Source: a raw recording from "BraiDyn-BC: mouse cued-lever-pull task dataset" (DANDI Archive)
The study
25 mice were trained over 15 sessions to pull a lever after a tone for water while calcium activity was imaged across the dorsal cortex. The collection was made to relate cortex-wide activity to movement and to behavioural change during learning; the mice were also imaged at rest and, after training, under anaesthesia with sensory stimuli.

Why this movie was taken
It is one excerpt of a sensory-stimulation session, not chosen for its content. Male mouse VG1-GC#63 (VGluT1-Cre::Ai162, 200 days old), anaesthetised and head-fixed, expresses GCaMP6s in excitatory neurons; signals are population activity through the intact skull, not single cells. Olfactory bulbs are at top, visual cortex at bottom, left hemisphere on the left. Left panel: blue-excited fluorescence, fixed contrast. Right panel: blue dF/F minus violet dF/F (reduces blood-flow signals; some remain on vessels), against each pixel's 25th percentile in the clip, -4.2% (black) to +25.1% (white). Stimuli: right whisker pad 3.8-4.8 and 33.6-34.6 s; flashing light to left eye 14.8-15.8 and 43.2-44.2 s; white noise 24.2-25.2 and 52.0-53.0 s. The clip runs 0-59.4 s, 199 frames about 0.3 s apart, each averaging 9 raw frames, so faster changes are blurred. Motion-corrected by the authors; bleaching uncorrected. No behavioural video; spatial scale not recorded.

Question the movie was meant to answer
Does cortical activity change with each stimulus, where and when, and what happens between stimuli?

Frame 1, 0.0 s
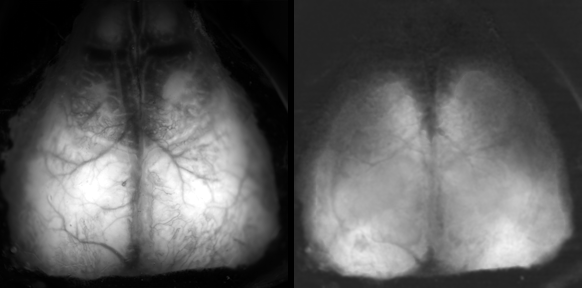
The dorsal cortex is already active before any stimulus: excitatory populations in posterior, visual-area cortex of both hemispheres sit well above their low-activity reference, with a weaker rise in medial frontal (motor) cortex. Anterolateral cortex is quieter, especially on the right, and the olfactory bulbs show almost no change. This roughly bilateral pattern without input is probably one phase of the slow spontaneous activity known under anaesthesia, when callosal and thalamocortical loops swing populations between active and silent states. A single frame cannot show that rhythm, and uncorrected bleaching could inflate early values.

GCaMP6s brightens when spiking lets calcium into glutamatergic neurons, and it decays over about a second. Each patch sums many cell bodies, dendrites and axons, weighted toward upper layers. Raw fluorescence also reflects expression and optics, with the midline sinus and branching vessels absorbing light, so activity is better judged from the corrected dF/F.

The stimuli test three thalamic routes. Right-whisker input should cross to left barrel cortex, left-eye light should drive mainly right visual cortex, and noise should reach auditory cortex at the lateral edges, perhaps only partly in view. Each response must emerge from this strong background, so what a stimulus evokes may depend on the cortical state it meets.

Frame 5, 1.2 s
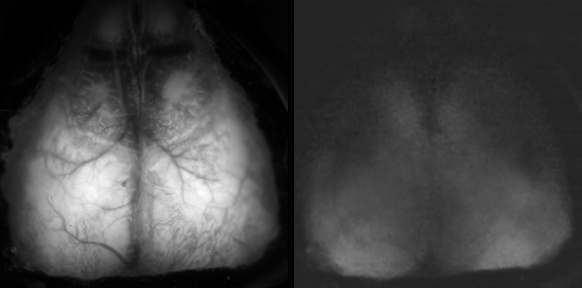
Excitatory populations across both hemispheres fall quiet together, with no stimulus to trigger or end the episode. Activity changes little in the first 0.3 s, then drops steeply by 1.2 s. Posterior medial cortex, probably retrosplenial, dims early. Anterolateral cortex is now near its low-activity reference, while visual-area cortex and, faintly, medial frontal cortex stay above it. Those two areas started highest, so the residue may be calcium still clearing rather than continued firing.

This fall is about as fast as GCaMP6s itself decays, so spiking probably stopped or dropped sharply near the start of the clip. It fits the end of an active phase, when recurrent excitation fails and cortical neurons go silent together, as known from slow oscillations under anaesthesia. My earlier caution about bleaching now looks minor: bleaching should not remove this much signal in a second. One fall does not yet show a rhythm.

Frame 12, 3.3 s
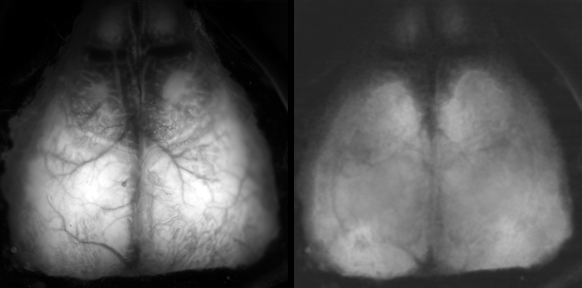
Excitatory populations in both hemispheres finish falling silent, then ignite together into a more widespread active phase, with the first stimulus still half a second away. Activity reaches its low near 1.8 s, when even visual-area cortex has almost faded, which supports clearing calcium as the source of the earlier residue. Posterior cortex, visual and probably retrosplenial, rises first at 2.1 s while anterolateral, probably somatosensory, cortex is still dimming. By 2.4 s medial frontal cortex has risen on both sides too, and anterolateral cortex lags. Nearly the whole dorsal cortex is active by 3.3 s.

This return makes slow active–silent alternation more convincing. Recurrent excitation probably restarted in the more excitable posterior regions and recruited frontal and then lateral cortex through long-range cortical and thalamic loops, with callosal axons keeping the hemispheres aligned. Slow GCaMP6s kinetics and weaker lateral signal could exaggerate the lag.

The olfactory bulbs also brighten faintly, perhaps from cortical feedback or breathing-linked input. Whisker input at 3.8 s may therefore meet cortex that is already strongly active, where an added response could be hard to separate.

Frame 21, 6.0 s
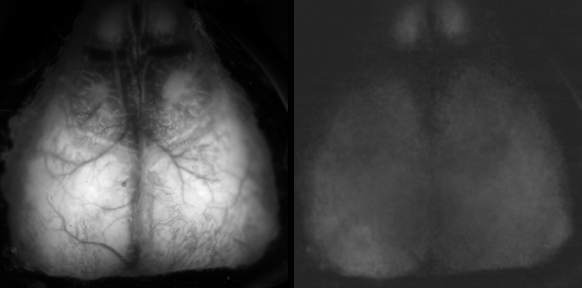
The cortex dips as the whisker stimulus begins, surges again during it, then falls silent in both hemispheres soon after it ends. Visual-area populations strengthen by 3.6 s, before the stimulus. At 3.9 s most areas slip back slightly while a central-parietal patch rises in each hemisphere. From 4.2 s activity climbs to a peak at 4.5 s, growing fast in lateral somatosensory cortex on both sides. A left lateral focus keeps rising to 4.8 s, when nearly everything else, including its right counterpart, is already falling. Right-whisker input crossing through the thalamus could have driven the surge and sustained that left focus. Because the cortex was already active and both sides take part, an ongoing wave could explain it too; one trial cannot tell.

Signal drops steeply from 4.8 to 6.0 s, repeating the earlier collapse, with left visual cortex among the last to clear. The shutdown's timing could be an offset effect or chance.

The olfactory bulbs brighten through the phase, peak at about 5.1–5.4 s and begin to fade by 6.0 s, trailing the cortical peak by under a second. Delayed cortical feedback could produce this, as could breathing-linked or local bulb activity.

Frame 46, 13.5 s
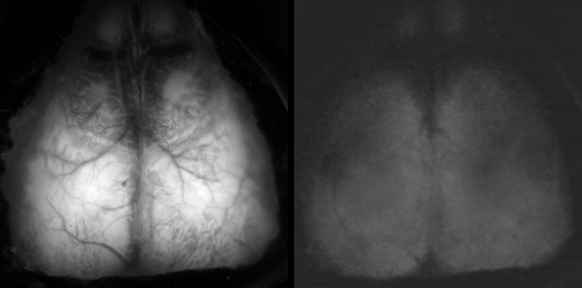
Excitatory populations cycle twice more between silence and activity with no stimulus, so the alternation sustains itself and the shutdown after the whisker stimulus was probably an ordinary ending. Both hemispheres are silent by 7.2 s, peak near 9.0 s, are silent again from 10.5 to 12.9 s, and have reactivated by 13.5 s, roughly 5 s per cycle. The low at 12.6–12.9 s is the deepest so far, suggesting more complete silence and calcium clearance, though residual blood-flow signal may contribute.

Both phases start in central-parietal cortex, probably limb/trunk somatosensory or posterior parietal, mainly on the left: a patch there brightens at 7.8 s and again at 12.9 s while its surroundings still dim, and excitation covers most of the cortex within about 0.6 s. Recruitment then varies. At 8.4 s a visual-area patch in each hemisphere stays quiet inside active cortex; by 9.6 s the right patch is among the most active regions. At 13.5 s, anterolateral cortex lags instead. This weakens my earlier idea that visual cortex is a fixed early starter. Late patches may be recovering from recent firing, through adaptation or synaptic depression.

The olfactory bulbs fade gradually across both cycles, with only a small bump near 9 s, favouring a mainly slower drive. Light at 14.8 s will probably arrive during or just after an active phase.

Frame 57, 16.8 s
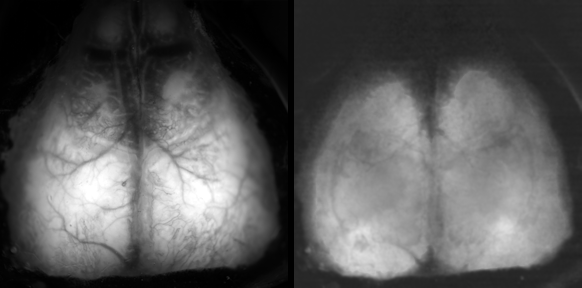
The cortex ends one active phase around light onset, and right visual cortex then brightens alone during the flash, probably a crossed visual response. The whole dorsal cortex is active by 14.1 s and already falling from 14.4 s, so the light did not start this collapse. Visual-area patches outlast their surroundings on both sides at 15.0 s. At 15.3 s, half a second into the light, right posterior visual cortex gains about 1.6% dF/F while the matching left cortex loses about 2.3% and most other regions keep dimming. Clearing calcium cannot produce a rise, so neurons there fired anew, as expected if left-eye input crosses through the thalamus to right visual cortex. By 15.6 s the left patch has nearly faded while the right remains clearly active. One trial cannot exclude a chance local burst.

Both hemispheres reactivate from 15.9 s and strengthen by 16.8 s, well short of the roughly 5 s cycle. Visual input may have hastened recruitment, but this phase starts in medial frontal and lateral cortex while both visual patches still dim, and early spontaneous ignition is equally possible. The bulbs stay dim during this strong phase, again suggesting separate drive.

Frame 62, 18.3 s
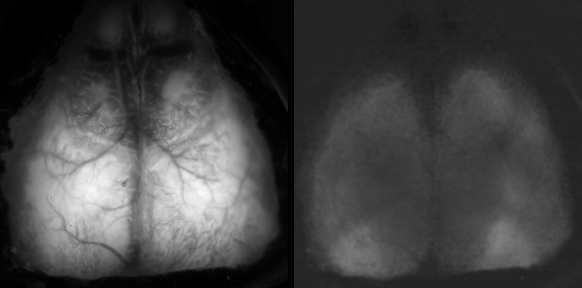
Visual-area populations reach their peak late in this active phase, then excitatory cells across both hemispheres fall quiet, more than a second after the light ended. Left visual cortex leads at 16.5 s; the right catches up by 16.8 s and peaks higher at 17.1 s, together with a band just anterolateral to it, while frontal cortex has already stopped rising. Late recruitment of right visual cortex fits recovery from its recent firing, though delayed facilitation by the flash is possible.

Activity then drops steadily except in a frontal-to-anterolateral band, which brightens again on both sides at 17.7 s while all other regions fall; its neurons probably fired a second, local burst. Central-parietal cortex is nearly silent by 18.3 s, while visual patches persist on both sides, more strongly on the right. They started highest and only decline, so slow calcium clearance could explain most of this without continued spiking. This differs from 15.3 s, when right visual cortex actually brightened during the light.

The olfactory bulbs dip slightly as cortex quiets, too faintly to establish coupling.

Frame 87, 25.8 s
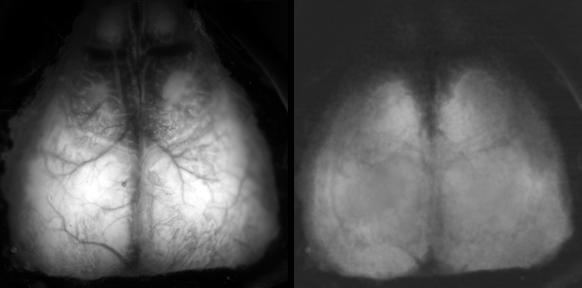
Excitatory populations pass through two more active phases, each beginning frontally and laterally and recruiting posterior cortex later. From 19.2 s, with no stimulus, a frontal-to-anterolateral band becomes active, first and more strongly on the right, while central-parietal cortex is silent. By 20.7 s nearly all dorsal cortex is active and visual areas are strongest. Silence follows, deepest near 23.4 s.

The same band restarts at 23.7 s, this time mainly on the left, half a second before the white noise begins at 24.2 s. The noise therefore did not start this phase. By 24.6 s the band is strongly active on both sides while visual cortex remains silent; by 25.8 s activity has spread posteriorly, and right anterolateral cortex is already dimmer. This looks like a travelling front, probably carried by local recurrent excitation and longer-range loops. Auditory input could still have added to it: the posterolateral margin rises somewhat faster on the right than the left at 24.6 s, but a distinct auditory response cannot be separated from the wave.

Anterolateral cortex is therefore not a consistent late follower, as earlier phases suggested.

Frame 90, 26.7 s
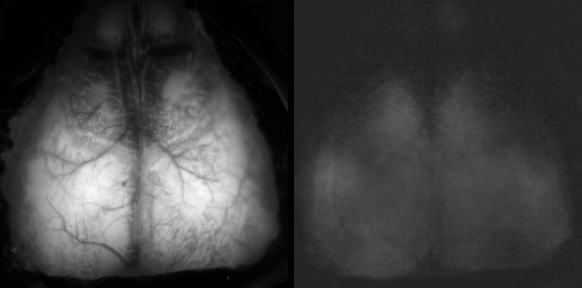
Excitatory populations across both hemispheres fall silent together about 1.5 s after the noise ended, closing the active phase that was spreading posteriorly. Activity is already dropping at 26.1 s and keeps falling steeply through 26.4–26.7 s, as in the unstimulated collapses, so the noise need not have triggered the shutdown. Anterolateral cortex, among the first recruited, clears early, especially on the right. Medial frontal cortex also started early yet lingers, so silence does not simply follow recruitment order.

Visual-area patches no longer outlast their surroundings, so that persistence is not a fixed property of visual cortex. Instead, posterolateral cortex fades least on both sides, most clearly on the left. The left strip was no brighter than frontal cortex at 25.8 s but slightly exceeds it by 26.7 s, so calcium clearance from a higher start does not easily explain it. Firing there probably continued longer or began later. Its location could include auditory cortex, but a late-arriving spontaneous wave fits equally well.

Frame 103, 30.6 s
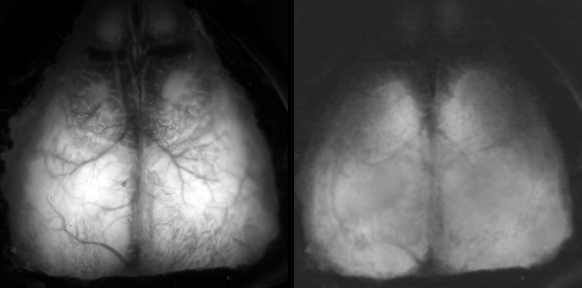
Excitatory populations reach near-complete silence at 27.3 s, then produce two active phases about 2 s apart with no stimulus. At 27.9 s the first restarts faintly in medial frontal and posterior cortex, favouring the right posterolateral side. By 28.8 s nearly all dorsal cortex is active except a weaker central-parietal patch in each hemisphere. Activity falls steeply by 29.4 s but stays above the earlier low, then rises frontally and laterally at 30.0 s and strongly in medial frontal and posterior cortex by 30.6 s.

Recurrent drive probably failed only briefly or incompletely, letting still-active populations reignite their neighbours; calcium lingering through a short silence would look similar. Right anterolateral cortex dims from 30.0 to 30.6 s while posterior cortex strengthens, so regions can leave an active phase separately, again like a travelling wave.

Such quick unstimulated reactivation weakens my suggestion that the flash hastened the 16.2 s phase: the roughly 5 s cycle is not fixed.

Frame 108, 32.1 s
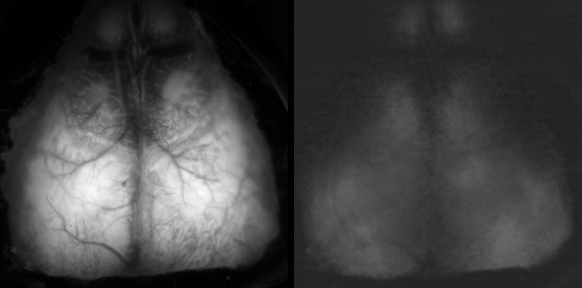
Excitatory populations reach a brief peak at 30.9 s, then fall silent in both hemispheres with no stimulus present. Right visual-area cortex strengthens sharply within a single 0.3 s step, and medial frontal cortex peaks with it. By 31.2 s posterior medial cortex, probably retrosplenial, is already dimming while right visual cortex stays strong. The rest follows steeply through 31.5–32.1 s, so the shutdown again starts medially, as near the clip's beginning.

Right visual cortex started highest, so clearing calcium can explain much of its residue. A small right central-parietal patch, probably trunk or limb somatosensory cortex, is different: it hardly stood out at the peak but outlasts its surroundings from 31.5 s, with no clear left counterpart. Its neurons probably stopped firing slightly later, so silence is not perfectly bilateral.

The olfactory bulbs brighten as cortex quiets, repeating the 6.0 s pattern without whisker input. That supports a separate or delayed drive. Whisker input at 33.6 s may meet quieter cortex than before, unless another phase ignites first.

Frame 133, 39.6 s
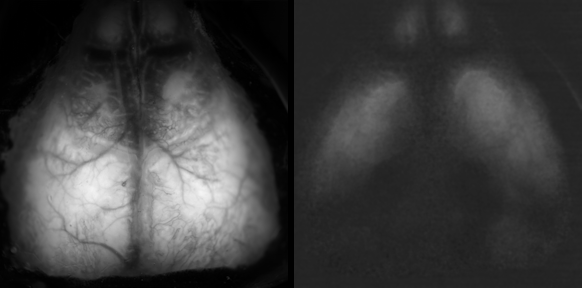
Excitatory populations reach near-complete silence by 33.3–33.6 s, then ignite across both hemispheres within about 0.3 s of whisker onset, peaking at 34.5 s. Whisker input met rested cortex, so thalamic drive probably triggered this recurrent wave; in slow-wave states elsewhere, sensory stimuli evoke waves reliably once about 2 s have passed since the last one [PMC9722264]. Coincidence with a spontaneous phase remains possible, since another peaks unstimulated at 37.8–38.1 s. No left barrel focus leads the wave, but left lateral somatosensory cortex holds its peak to 34.8 s while its right counterpart and most other cortex already fall, compatible with crossed input. A left lateral strip still outlasts its surroundings at 36.0 s, though a similar strip lingered after the noise.

Visual areas are the quietest cortex at 36.0–37.2 s. The next phase starts in right parietal cortex at 36.9 s, reaches parietal and posterior medial cortex of both hemispheres by 37.2 s, and leaves right visual cortex strongest by 38.1–38.4 s.

From 38.4 to 39.3 s a frontal-to-anterolateral band brightens on both sides while all posterior cortex falls. This rise marks new, regionally confined firing rather than activity that never stopped. By 39.6 s right visual cortex, the brightest before, is nearly silent, which weakens my calcium-clearance explanation.

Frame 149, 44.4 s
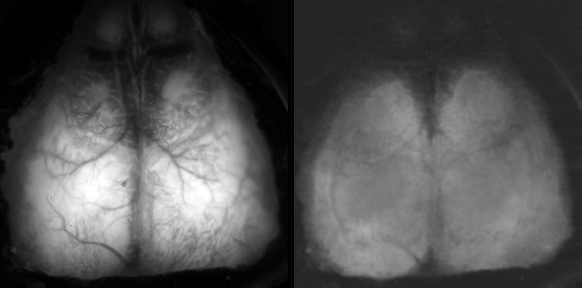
Excitatory populations fall into their longest silence so far, then reignite across both hemispheres around the flash. The frontal-to-anterolateral band fades in place by 40.5 s without recruiting posterior cortex, so the regional wave of 39 s failed to spread, perhaps because posterior neurons had only just stopped firing. Signal keeps sinking until 42.9 s, longer than calcium clearance alone would probably take, so residual blood-flow signal may contribute.

Light begins at 43.2 s, and ignition is already visible in the same 0.3 s frame, in right frontal and right lateral cortex. By 43.5 s these foci lead a weaker left band, while visual cortex remains near its low. Right posterior visual cortex leaves that low slightly ahead of the left, as crossed input predicts, but the whole right hemisphere leads this phase. Nearly the whole dorsal cortex is active by 44.4 s, without a dominant right visual focus. A spread from primary visual cortex therefore looks unlikely. Nonspecific thalamic drive could have triggered this rested cortex, but the very early start and the resemblance to the unstimulated onset at 19.2–19.5 s favour spontaneous ignition.

The olfactory bulbs stay bright after cortex quiets and fade by 42.9 s, again favouring separate or delayed drive.

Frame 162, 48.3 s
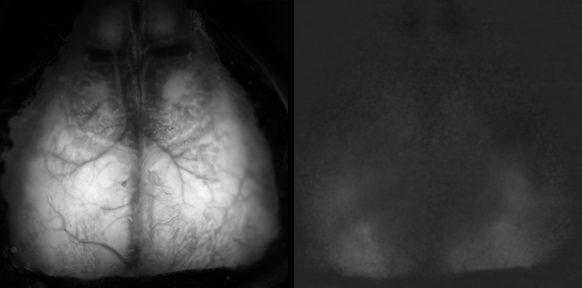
Visual-area populations keep firing while the rest of the cortex begins to fall silent, and a second, stronger global phase follows. Left visual cortex brightens almost alone at 44.7 s and holds its level at 45.0 s, 0.8 s after the light ended, as its surroundings dim. At 45.3 s visual cortex brightens sharply on both sides while frontal and anterolateral cortex keep fading, so lingering calcium cannot explain it. By 46.2 s nearly the whole dorsal cortex has reignited, with both visual areas strongest.

Visual cortex probably helped restart this phase through recurrent and long-range excitation. A delayed flash effect is possible, since strong late visual activity also followed the first flash. However, the left side leads at 44.7 s, opposite to the expected crossed response, and unstimulated phases show strong visual activity and quick reactivation too.

Activity keeps building to 46.5 s, when visual areas reach the top of the display range, then collapses from 47.1 s, leaving residue in visual and right posterolateral cortex at 48.3 s. The bulbs now dip below their surroundings, so they do not always brighten as cortex quiets.

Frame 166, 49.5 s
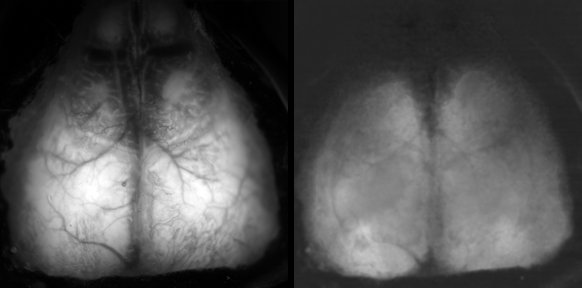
Posterior visual-area populations restart an active phase with no stimulus present, and excitation then spreads forward until nearly the whole dorsal cortex is firing. At 48.6 s the posterior edge brightens on both sides, more strongly on the right, while right posterolateral residue and the rest of cortex still dim. This is therefore new firing, not lingering calcium. By 48.9 s activity reaches medial frontal cortex along the midline while anterolateral cortex stays near its low, especially on the right; it joins from 49.2 s.

This back-to-front order opposes the frontal-lateral starts at 19.2 and 23.7 s and differs from the central-parietal starts at 7.8 and 12.9 s, so no single region paces the waves. Visual neurons were probably the last to fall silent and the first to regain recurrent drive, with the medial path reflecting long-range retrosplenial–frontal connections. Visual cortex leading without light also weakens a flash explanation for 45.0–45.3 s.

Left visual cortex is strongest by 49.5 s, though its sharp curved border follows a vessel. The bulbs stay dim.

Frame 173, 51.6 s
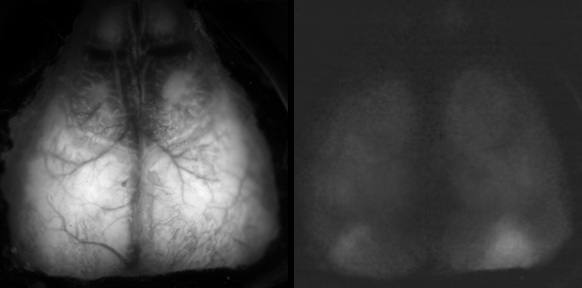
Right visual-area populations fire in a late burst while excitatory cells elsewhere fall silent, with no stimulus present. Medial frontal and central-parietal cortex strengthen through 49.8–50.1 s, completing the forward spread, while both visual areas slip back from a shared peak at 49.5 s. Posterior medial cortex, probably retrosplenial, already dims by 50.1 s, so shutdown again starts medially. Right visual cortex then rises again, sharply at 50.4 s, peaks at 50.7 s and is still high at 51.0 s, when most other regions have dropped steeply. Its firing therefore outlasted the general collapse; calcium clearance from a higher start cannot explain this.

The left and right visual areas thus peak together once, but only the right fires a full second burst about 1.2 s later; the left barely pauses in its decline. Callosal coupling can align the global phase without locking these areas together. Local recurrent or thalamocortical drive probably sustained the right side. Because this happened long after any light, a spontaneous right visual burst remains a possible alternative for the rise during the first flash.

By 51.6 s only fading visual residue remains, so noise at 52.0 s will probably meet mostly quiet cortex.

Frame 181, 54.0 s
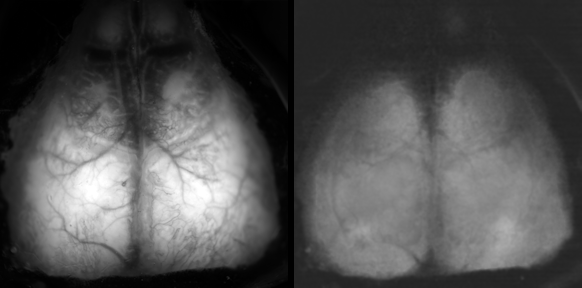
Excitatory populations fall nearly silent, then a new active phase grows from a focus in right central-parietal cortex, probably limb/trunk somatosensory or posterior parietal. Right visual residue fades through 52.5 s. The parietal focus starts to rise at 52.5 s and strengthens by 53.1 s while anterolateral cortex sinks further, so it marks new firing. A weaker matching patch appears on the left by 53.1 s, probably through callosal axons or shared thalamic drive. By 53.7 s most of the cortex is active, with anterolateral cortex lagging; by 54.0 s that lag has shrunk and right visual cortex is strongest.

This central start resembles the unstimulated ones at 7.8, 12.9 and 36.9 s. It arises during the noise, but away from the expected auditory cortex, so nonspecific thalamic drive or chance ignition is likelier than auditory spread.

The right posterolateral margin also brightens at 52.2–52.5 s, just after noise onset, while visual residue and most of the cortex dim. This is new firing, not residue, and its position lateral to visual cortex could include auditory or temporal association cortex. It is the best candidate here for a sound response, but it is small (about 1% dF/F), has no left counterpart, and similar small rises occur there without noise.

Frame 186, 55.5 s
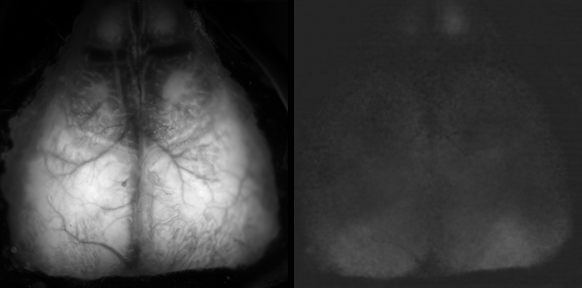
Excitatory populations reach a brief peak at 54.3 s and then fall silent in both hemispheres, about 1.3 s after the noise ended. Visual-area cortex strengthens last, most sharply on the right. By 54.6 s the rest of the cortex is dropping, but both visual areas have lost little, so their firing probably continued slightly longer. From 54.9 s they decline with everything else, leaving a residue that clearing calcium can explain. The right parietal focus that began this phase clears with its neighbours, so the site that ignites a wave need not sustain it. No lateral, auditory-like focus emerges after the noise.

The olfactory bulbs, mainly the right, begin brightening while cortex is still near its peak and outshine most of it by 55.5 s. VGluT1-expressing mitral and tufted cells are a plausible source. Local or breathing-linked drive still fits, but this early start keeps slow cortical feedback possible, and the bulbs' failure to brighten near 48.3 s argues against fixed coupling.

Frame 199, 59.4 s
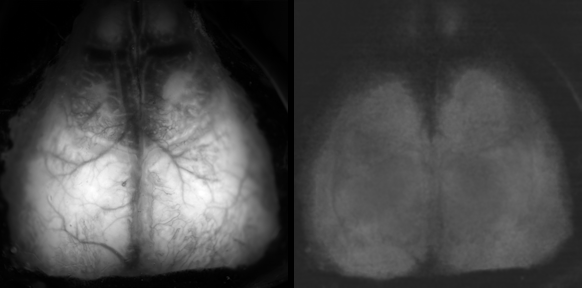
Excitatory populations sink into deep silence, then ignite almost the whole dorsal cortex with no stimulus present. Right visual residue is gone by 56.7 s, but signal keeps falling to 57.9 s, probably slow calcium clearance plus some residual blood-flow signal. A left lateral focus brightens alone at 57.0 s and fades without spreading, a failed local ignition. By 58.2 s frontal cortex on both sides and lateral foci, left and right, are rising, while visual and central-parietal patches stay near their low. Within another 0.6 s those areas have joined, probably recruited by recurrent and long-range excitation from rested, excitable cortex. Central-parietal cortex remains weaker, and activity is already easing by 59.4 s.

Because a left lateral focus arises here spontaneously, the left lateral persistence after the noise and both whisker stimuli is weaker evidence for sensory responses. Across the clip, similar waves occur with and without stimuli, so a wave alone does not show a response. The stronger cues are the brightening confined to right visual cortex during the first flash and the ignition of silent cortex just after the second whisker onset.

The right olfactory bulb stays bright through the cortical silence, again favouring a separate or slower drive.

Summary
Excitatory populations across the dorsal cortex alternated between active phases and near-silence throughout the clip. Recurrent excitation, with callosal and thalamocortical loops, probably ignited and aligned the hemispheres; adaptation or synaptic depression probably ended each phase. These mechanisms come from other work on anaesthetised cortex, and the movie shows only their population outcome.

Activity present at 0 s collapsed by 1.8 s and returned by 3.3 s. Later phases began at irregular intervals of roughly 2–6 s, with short gaps (28.8 to 30.6 s) and a long silence (about 40–43 s). Starting sites varied: posterior cortex at 2.1 and 48.6 s, central-parietal cortex at 7.8, 12.9, 36.9 and 52.5 s, and frontal-lateral cortex at 19.2, 23.7, 43.2 and 58.2 s. Visual areas often peaked highest or latest (17.1, 50.7 s), but could also stay quiet (36.0–37.2 s). Frontal-anterolateral cortex sometimes fired again as the rest fell silent (17.7, 38.4–39.3 s). Collapses were nearly bilateral, with regional differences in timing. GCaMP6s decay blurs exactly when firing stopped. The last phase, near 59 s, was weaker than many earlier ones.

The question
Partly. Between stimuli, widespread active phases clearly arise without input (8.4–9.6, 20.7, 30.6, 49.5 and 58.2–59.4 s). Responses to stimuli are harder to prove because waves look alike with and without them.

Whisker: probably yes. Silent cortex ignited on both sides within about 0.3 s of the second onset (33.9 s), and activity surged from 4.2 s during the first. Left lateral somatosensory cortex outlasted the right both times, without a distinct leading barrel focus. In another session of this mouse and in a second mouse, all four whisker stimuli were likewise followed by a rise within 0.6 s; six of six is unlikely by chance. Other work finds that sensory stimuli evoke such waves outside a refractory period of about 2 s [PMC9722264].

Light: probably once. During the first flash right posterior visual cortex brightened alone while everything else fell (15.3 s), as crossed input predicts. Around the second flash a global phase began in right frontal and lateral cortex as the light came on (43.2 s), so no separate visual response can be shown.

Noise: not shown. The first wave began at 23.7 s, before the sound. During the second, a small right posterolateral rise (52.2–52.5 s) is a candidate only.

With two trials per stimulus, many trials sorted by prior cortical state are still needed.

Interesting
1. Wave origin changes between phases (central-parietal at 12.9 s, frontal-lateral at 19.2 s, posterior at 48.6 s). Shifting onset foci with rapid spread are also reported in rats under deep isoflurane [PMC7835516]. Excitability may shift with each region's recent firing. I am fairly sure of the variation, less of the cause. Long, faster recordings could test whether preceding local silence predicts the next origin; brief optogenetic silencing could test causality.

2. One visual cortex can fire without the other. Both peaked together at 49.5 s, then the right alone fired a full second burst, peaking at 50.7 s as the rest collapsed. Local or thalamocortical drive may override callosal alignment. I am moderately sure; electrodes in both visual cortices and thalamus, with callosal silencing, could test this.

3. The olfactory bulbs brighten on a slow schedule of tens of seconds that does not follow cortex (high near 5, 35–39 and 55 s), sometimes more on the right. Smaller, faster bulb changes do trail cortical phases by about 0.6 s on average. Breathing-linked input could drive the slow part and delayed cortical feedback the fast part; scattered cortical light or residual blood-flow signal could contribute. The slow dissociation is fairly clear, the sources uncertain. Recording respiration, blocking each nostril and imaging a calcium-insensitive reporter could separate these.

